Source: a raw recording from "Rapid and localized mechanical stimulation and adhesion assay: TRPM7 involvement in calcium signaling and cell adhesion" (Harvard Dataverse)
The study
The authors vibrate the soft gel beside human umbilical vein endothelial cells (HUVECs) with a glass probe and image intracellular calcium. One series varies the gel coating to change adhesion; another compares siRNA against the channel TRPM7 with non-targeting siRNA.

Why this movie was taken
It is one of many recordings, one field each, made to compare conditions; it was not picked as an example. This is the full-coating control of the adhesion series: 20 kPa polyacrylamide, Sulfo-SANPAH-activated and fully fibronectin-coated, no siRNA, 37 °C. Left: DIC. Right: the same field, YPet/ECFP ratio of the Cameleon sensor (higher = more calcium), log colour scale: blue ≤1.5, cyan 2.0, green 2.7, yellow 3.7, red ≥5. Brightness follows sensor fluorescence; colour in dim areas is unreliable. 40x widefield, about 0.4 µm per pixel (inferred). 19 unevenly spaced frames: every 30 s from 0 to 150 s, then 242, 248 and every 10 s from 258 to 308 s, then every 30 s to 458 s. The stimulus (about 207 Hz, probe about 6 µm from the cell edge, then lifted) falls in the unfilmed gap between frames 6 and 7; probe position is not logged. Fluorescence is smoothed and background-subtracted, with no bleach or drift correction.

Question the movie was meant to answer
Does the calcium ratio differ after the vibration from baseline, and if so where and for how long?

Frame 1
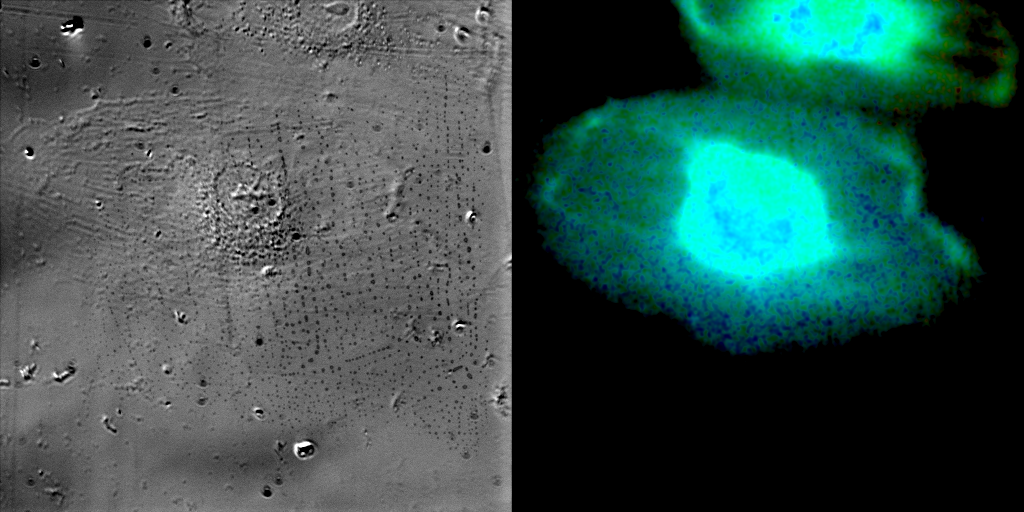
The system is a human umbilical vein endothelial cell, a type that lines vessels and senses force, here spread thinly on fibronectin-coated gel with part of a neighbour above it. On fibronectin, integrins gather into adhesions tied to actin stress fibres, so movement of the gel should pull on the cytoskeleton and membrane. Endothelial cells normally hold cytosolic calcium near 100 nM by pumping it out across the plasma membrane and into the ER. In earlier work with a similar probe, force raised it through stretch-sensitive channels, followed by IP3-driven ER release [PMC3203865]; TRPM7 is the candidate channel in this study. Cameleon reports this because calcium-bound calmodulin folds onto its partner peptide, increasing energy transfer from ECFP to YPet. The experiment will shake the gel beside the cell and ask whether calcium changes.

The cell now appears to be at rest before stimulation: its thick central region has a fairly even ratio of about 2, with no hot spot or wave. The neighbour's centre is similar, though its thin ends read higher, from about 2.2 to 2.7. In both cells a slightly lower patch curves around the nucleus in the granular cytoplasm, perhaps from organelle autofluorescence or sensor distribution rather than less calcium. The thin lamella contains little sensor, so single specks in its mottled ratio mean little, though a change shared across a whole stretch could still be read. One frame cannot exclude slow spontaneous oscillations; the following baseline frames will test that.

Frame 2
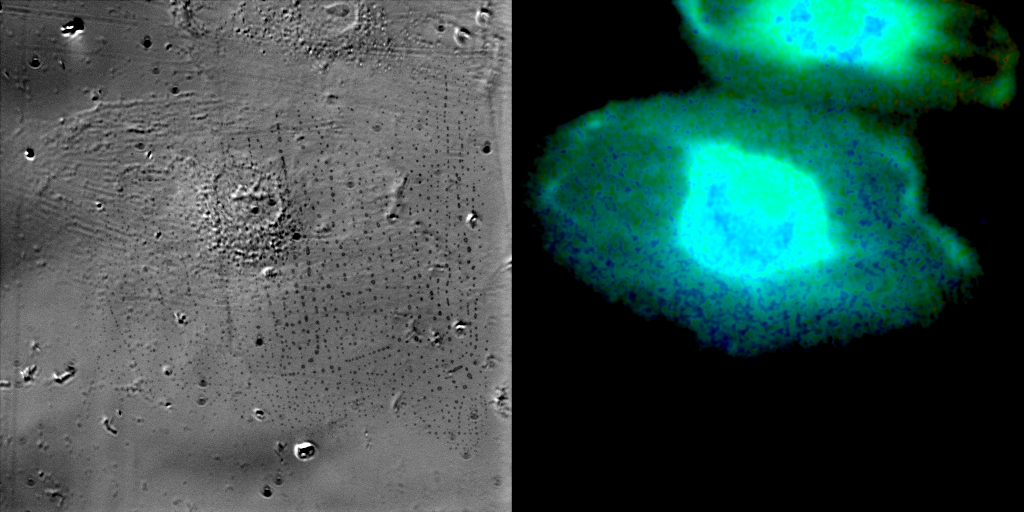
Both cells are holding calcium at a resting level: over this first baseline interval the thick central region stays near a ratio of 2, with no wave or local hot spot, and the nuclear region does not change. A steady ratio means calcium leaking into the cytosol is probably being balanced by pumping into the ER and out across the plasma membrane. A brief spike between frames could still have been missed.

The low-ratio patch keeps its place and shape, which favours a fixed structural cause over a calcium gradient, since free calcium should even out over these distances within seconds. In both cells it lies in the granular cytoplasm around the nucleus, where organelles probably exclude the sensor or add autofluorescence. Cell outlines are essentially unchanged, so the cell appears stably attached before the stimulus.

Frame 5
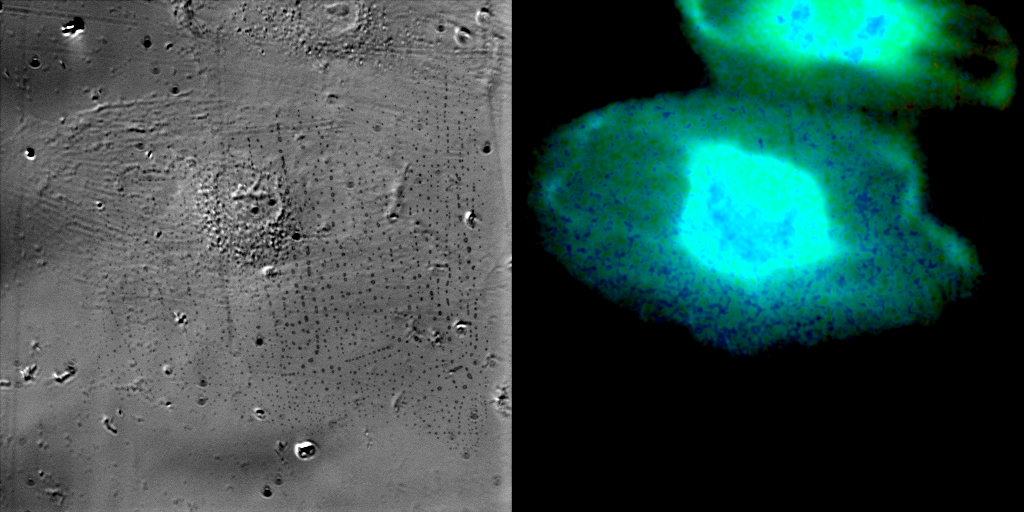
Both cells stay at resting calcium: across three more baseline frames, the main cell's thick centre holds near a ratio of 2, with no wave or hot spot, and the neighbour stays about as steady. This argues against large, slow spontaneous oscillations, which endothelial cells can show over a minute or more, though a transient lasting a few seconds would fall between samples. Leak and pumping therefore still appear balanced.

The main cell's centre may have drifted very slightly lower, but the change is close to frame-to-frame flicker, and YPet bleaching could cause it without calcium falling. The perinuclear low-ratio arc persists, further supporting a structural cause. Cell outlines and the granular cytoplasm hold their positions, so the cell is neither retracting nor visibly contracting.

By the recording schedule, this fifth frame is at about 120 s, still before stimulation, so it can serve as baseline for judging any later rise.

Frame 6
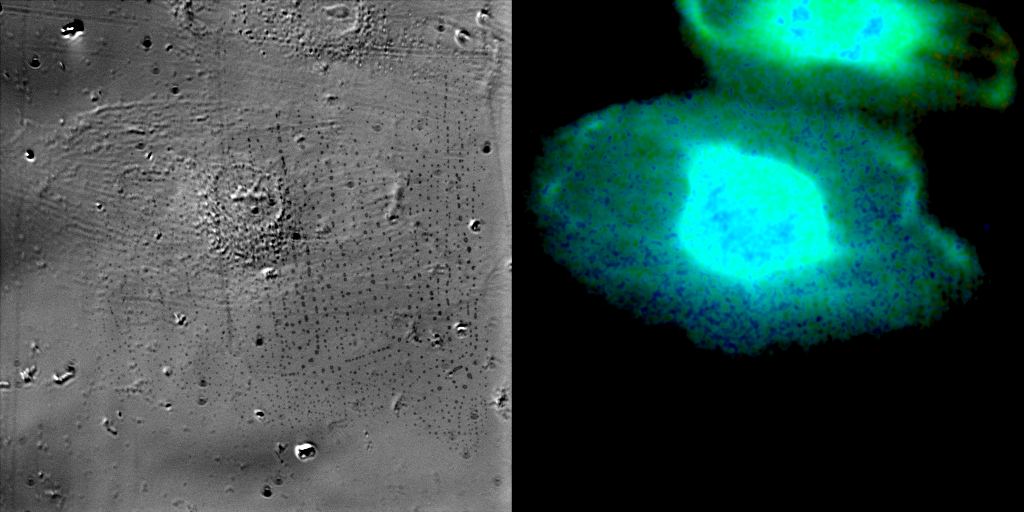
Both cells are still at resting calcium in what is, by the recording schedule, the sixth and last frame before the stimulus (about 150 s). The main cell's thick centre stays at a ratio of about 2.02, the same as in the preceding frame, with no wave or local rise, and the neighbour is also unchanged, so entry and leak still appear matched by pumping.

The slight downward drift of the earlier baseline has not continued, and over the whole baseline it amounts to only about 1%. YPet bleaching could account for that, and would make a later small rise harder to see rather than mimic one. The lamella, averaged over larger patches, is also steady to within a few per cent, so it can serve as a local baseline despite its mottling.

The perinuclear low-ratio arc keeps its contrast with the surrounding cytoplasm. The cell's outline holds, with no sign of retraction. In an earlier version of this protocol, imaging resumed immediately after the gel was shaken [PMC3203865], so the next frame should follow closely, though the exact delay is not logged and a very brief response could still be missed.

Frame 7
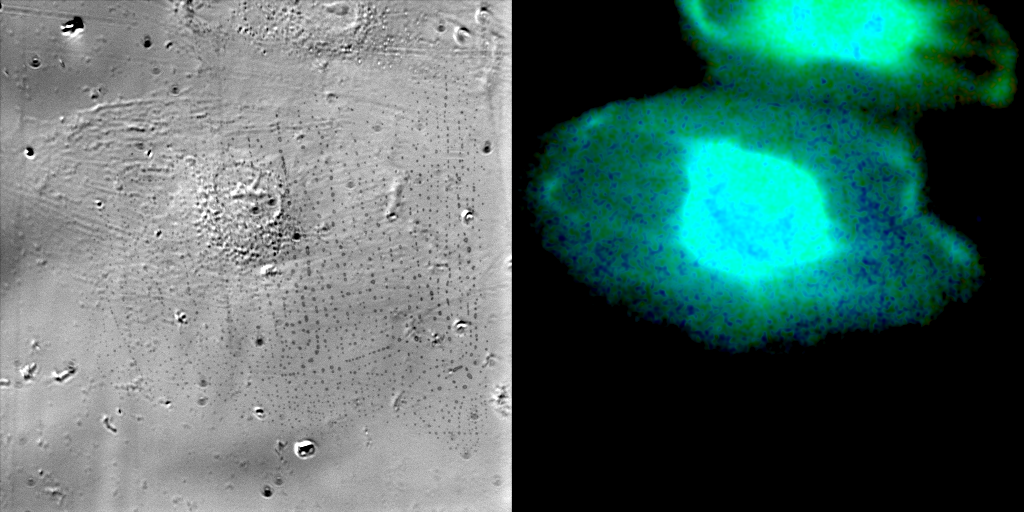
In this first frame after the vibration (about 242 s by the schedule), the main cell shows a small, local calcium rise in its lamella at the margin away from the neighbour. The ratio there climbs from a steady 1.92 to about 2.1, strongest at the edge and fading inward, while the thick centre stays near 2 and no wave crosses it. The sensor is sparse, but the change is shared across a broad stretch and is well beyond anything that lamella did during the baseline, so noise is unlikely.

Its timing fits a response to the gel movement: calcium probably entered, or was released from ER, near that margin and is being buffered and pumped away before it fills the cell. Earlier work on such cells found global responses in most, and in a minority local responses confined to the side near the probe [PMC3203865]. The probe's position is not logged here, so the match in place cannot be checked, and neither the source nor TRPM7 is identified. A larger rise just before this frame, now declining, is also possible.

The neighbour shows no rise at its margins. The perinuclear low-ratio arc persists in both cells, slightly weaker in the neighbour. The cell kept its spread outline, so the vibration caused no visible detachment or strong contraction.

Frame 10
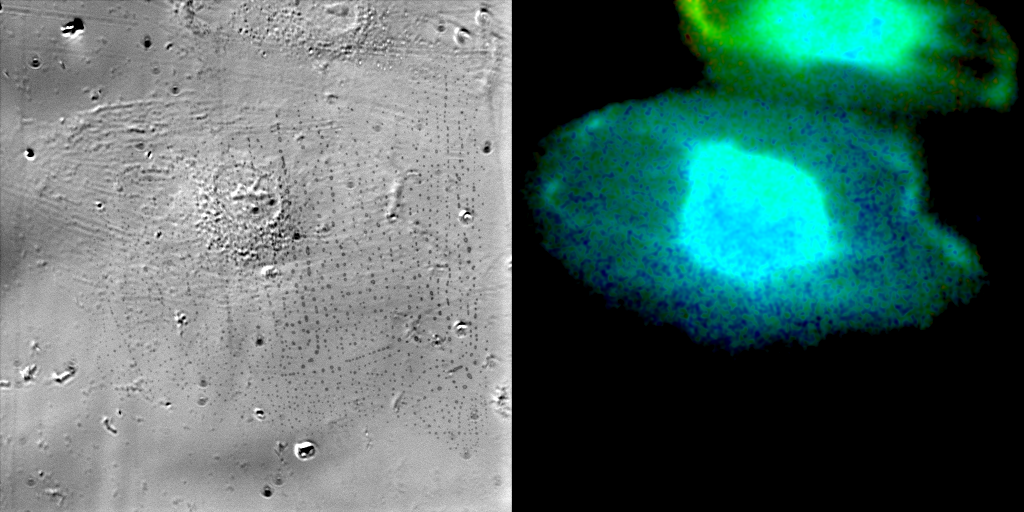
The main cell has cleared the small rise in its lamella. The raised stretch at the margin away from the neighbour drops from about 2.1 to 1.95 by 248 s on the schedule and is back at its baseline of about 1.9 by 258 s, so buffers and pumps removed most of the excess within about 6 s. Such quick clearance suggests that any entry or release there had already stopped. The cell's thick centre also reads about 1% lower than at 242 s, including the perinuclear low-ratio area, which may reflect bleaching under faster sampling or the end of a slight elevation.

The neighbour now shows a larger local rise. The ratio at the margin of one end climbs from about 2.25 to 2.9 in the newest frame (about 268 s), having been steady in the preceding ones. Its adjoining lamella also reads slightly higher, while its thick centre has barely changed. The margin carries enough sensor to make this a real change, and bleaching of YPet would lower the ratio. Calcium has probably begun entering or being released there, through plasma-membrane channels or nearby ER. One frame cannot show whether it will propagate. Beginning some 16 to 26 s after the first post-vibration frame, it could be a delayed response, signalling between cells, or spontaneous activity. Both cells keep their outlines.

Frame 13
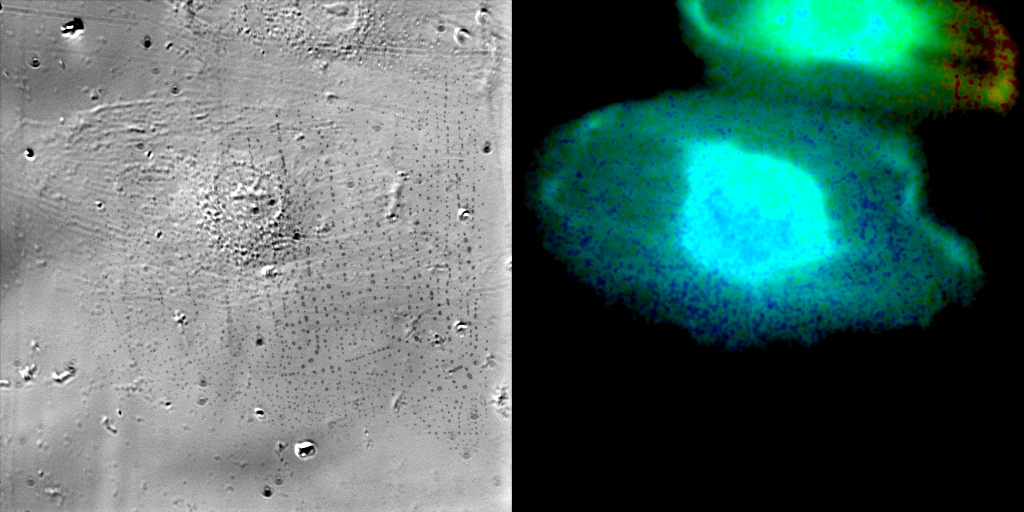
The neighbour is producing separate, local calcium rises at its two ends. The first has gone by the next sample (278 s by the schedule), without a visible wave crossing the cell. The opposite end then rises at 288 s and is still high at 298 s. Sensor is sparse there, but its brighter tip climbs too, from about 2.5 to 3.0 and then 3.5, so noise alone is unlikely and the source was probably still active at the second sample.

The part of the neighbour's body next to that end also reads slightly higher, from about 2.23 to 2.33, suggesting some calcium reaches it while buffers and pumps confine most to the end. Holding that gradient for about 10 s probably needs continuing entry or ER release; the sensor cannot say which, or implicate TRPM7.

The main cell shows no rise in this interval, its lamella margin away from the neighbour stays at baseline, and its perinuclear low-ratio area persists. With the neighbour's events starting only after the main cell's early lamellar rise had cleared, delayed response and spontaneous activity both remain possible.

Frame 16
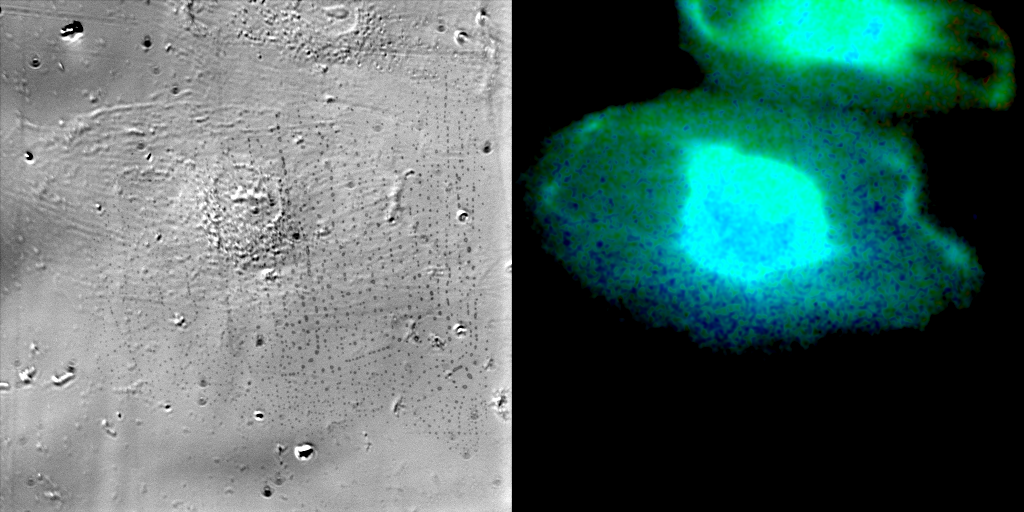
The neighbour has cleared the calcium rise at its end. That end was high at 298 s on the schedule, and by 308 s its brighter tip is back to about 2.5, staying near there at 338 and 368 s. The event therefore lasted between 10 and 30 s. Entry or release probably stopped, and pumps, buffers and diffusion into the cell body removed the excess within about 10 s. The adjoining part of the body fell with it, from about 2.33 back to 2.23, which supports the idea that its slight elevation was calcium spreading from the end. This also fits the earlier idea that a continuing source held the gradient.

The main cell now makes a second small, local rise, in the upper lamella beside the neighbour. It is absent at 338 s and present at 368 s, when the ratio goes from about 2.1 to 2.25 over a broad stretch and about 2.3 at the margin, fading inward with the thick centre unchanged. It is in a different place from the rise seen just after the vibration, so it is not a return at one site. Calcium probably entered or was released near this margin, but coming about two minutes after the vibration, it could be spontaneous. The cell's outline is unchanged, so no contraction or detachment is evident.

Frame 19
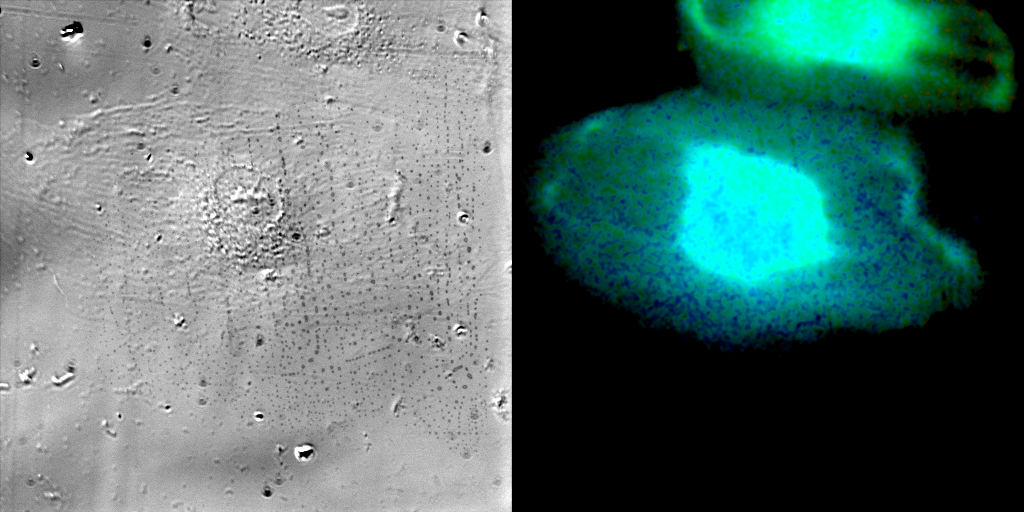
The main cell now makes its largest local calcium rise, in the lamella and margin on the side toward the neighbour. It is absent at 398 s on the schedule, present at 428 s and gone by 458 s. The sensor-rich ridge there climbs from about 2.1 to 2.8 together with the adjoining lamella, so this is more than noise, although the highest values at the thin edge are unreliable. The ratio declines inward, reaching its resting level about 30 µm from the margin, and the thick centre barely responds. Calcium therefore probably entered, or was released from ER, near that margin, then was buffered and pumped away before filling the cell.

The smaller lamellar rise at 368 s had faded by 398 s and lay farther along the same side, so it was a separate event.

Starting more than two and a half minutes after vibration, and resembling the neighbour's brief events, this is probably spontaneous or a late response. Other adherent cells make local calcium flickers without applied force, for example through Piezo1 near force-bearing adhesions [PMC6685976]. Sparse baseline sampling could have missed similar flickers. The main cell shows no sustained change from baseline; it made three brief local rises in the lamella, of which only the first, at 242 s, is well timed to the vibration. TRPM7's role remains untested here.

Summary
Endothelial cells keep cytosolic calcium low by pumping it into the ER and out across the plasma membrane, and Cameleon reports the balance between these pumps and calcium entry or release. Through the baseline (0–150 s by the recording schedule), the main cell's thick centre stayed near a ratio of 2, with no wave or hot spot. In the first frame after the vibration (242 s) the centre was unchanged, but the lamella at the margin away from the neighbour had risen from 1.92 to about 2.1; most of this was gone by 248 s and all by 258 s. The spread outline held.

Later changes were also local and brief. The neighbour's margin at one end rose at 268 s and recovered by 278 s. Its opposite end rose at 288–298 s and recovered by 308 s. The main cell's lamella beside the neighbour rose slightly at 368 s, and another part of that side rose more strongly, to about 2.8, at 428 s; each had recovered 30 s later. Each was probably a brief pulse of entry or ER release, contained by buffers and pumps before it could fill the cell. The source was not identified. By 458 s the main cell was close to baseline.

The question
Yes, but only slightly, locally and briefly. In the main cell, the lamella away from the neighbour was about 10% above baseline at 242 s and back within roughly 16 s, while the thick centre did not change. This is probably a weak local response to the vibration, or the end of a stronger one: in three other recordings of this condition the calcium rise was also present in the first frame after the vibration, whole-cell in two and confined to one side in the third, where it had largely faded 5 s later. Earlier work found global responses in 80% of such cells and local ones near the probe in 20% [PMC3203865]. Because those whole-cell rises lasted more than 10 s, one missed entirely here is unlikely, but not excluded.

The link to the vibration rests on timing, since the probe position is unknown. The rises at 268–298 s in the neighbour and at 368 and 428 s in the main cell cannot be assigned to it. Another cell of this condition made a similar margin rise at 60 s, before its stimulus, so such events can be spontaneous, and 30 s baseline sampling could miss them. TRPM7 is not tested.

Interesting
Calcium rises stayed at cell margins. This could mean clustered channels or peripheral ER release, with strong local clearance. In other adherent cells, traction forces alone evoke local Piezo1 flickers near adhesions [PMC6685976]. I am fairly confident of the confinement, but not of the source. Faster imaging with calcium-free medium, then with ER stores emptied, would separate entry from release.

The main cell's two late rises both occurred on the side facing the neighbour, one to two minutes after the neighbour's last event. Contact signalling or released ATP is possible, but coincidence is as likely from two events. Gap-junction or purinergic blockers, and isolated cells, would test this.

The perinuclear low-ratio patch persisted in both cells but weakened. In the neighbour its contrast was steady at about 12% through the baseline, about 9% at 242 s and 8% at the end; in the main cell it fell from about 7% to 5%. It is therefore not purely fixed. A slight calcium rise, organelle movement or focus change across the gap could explain it. I am moderately sure of the weakening, unsure of the cause. Unstimulated z-stacks with an organelle marker and a calcium-insensitive control sensor would help.

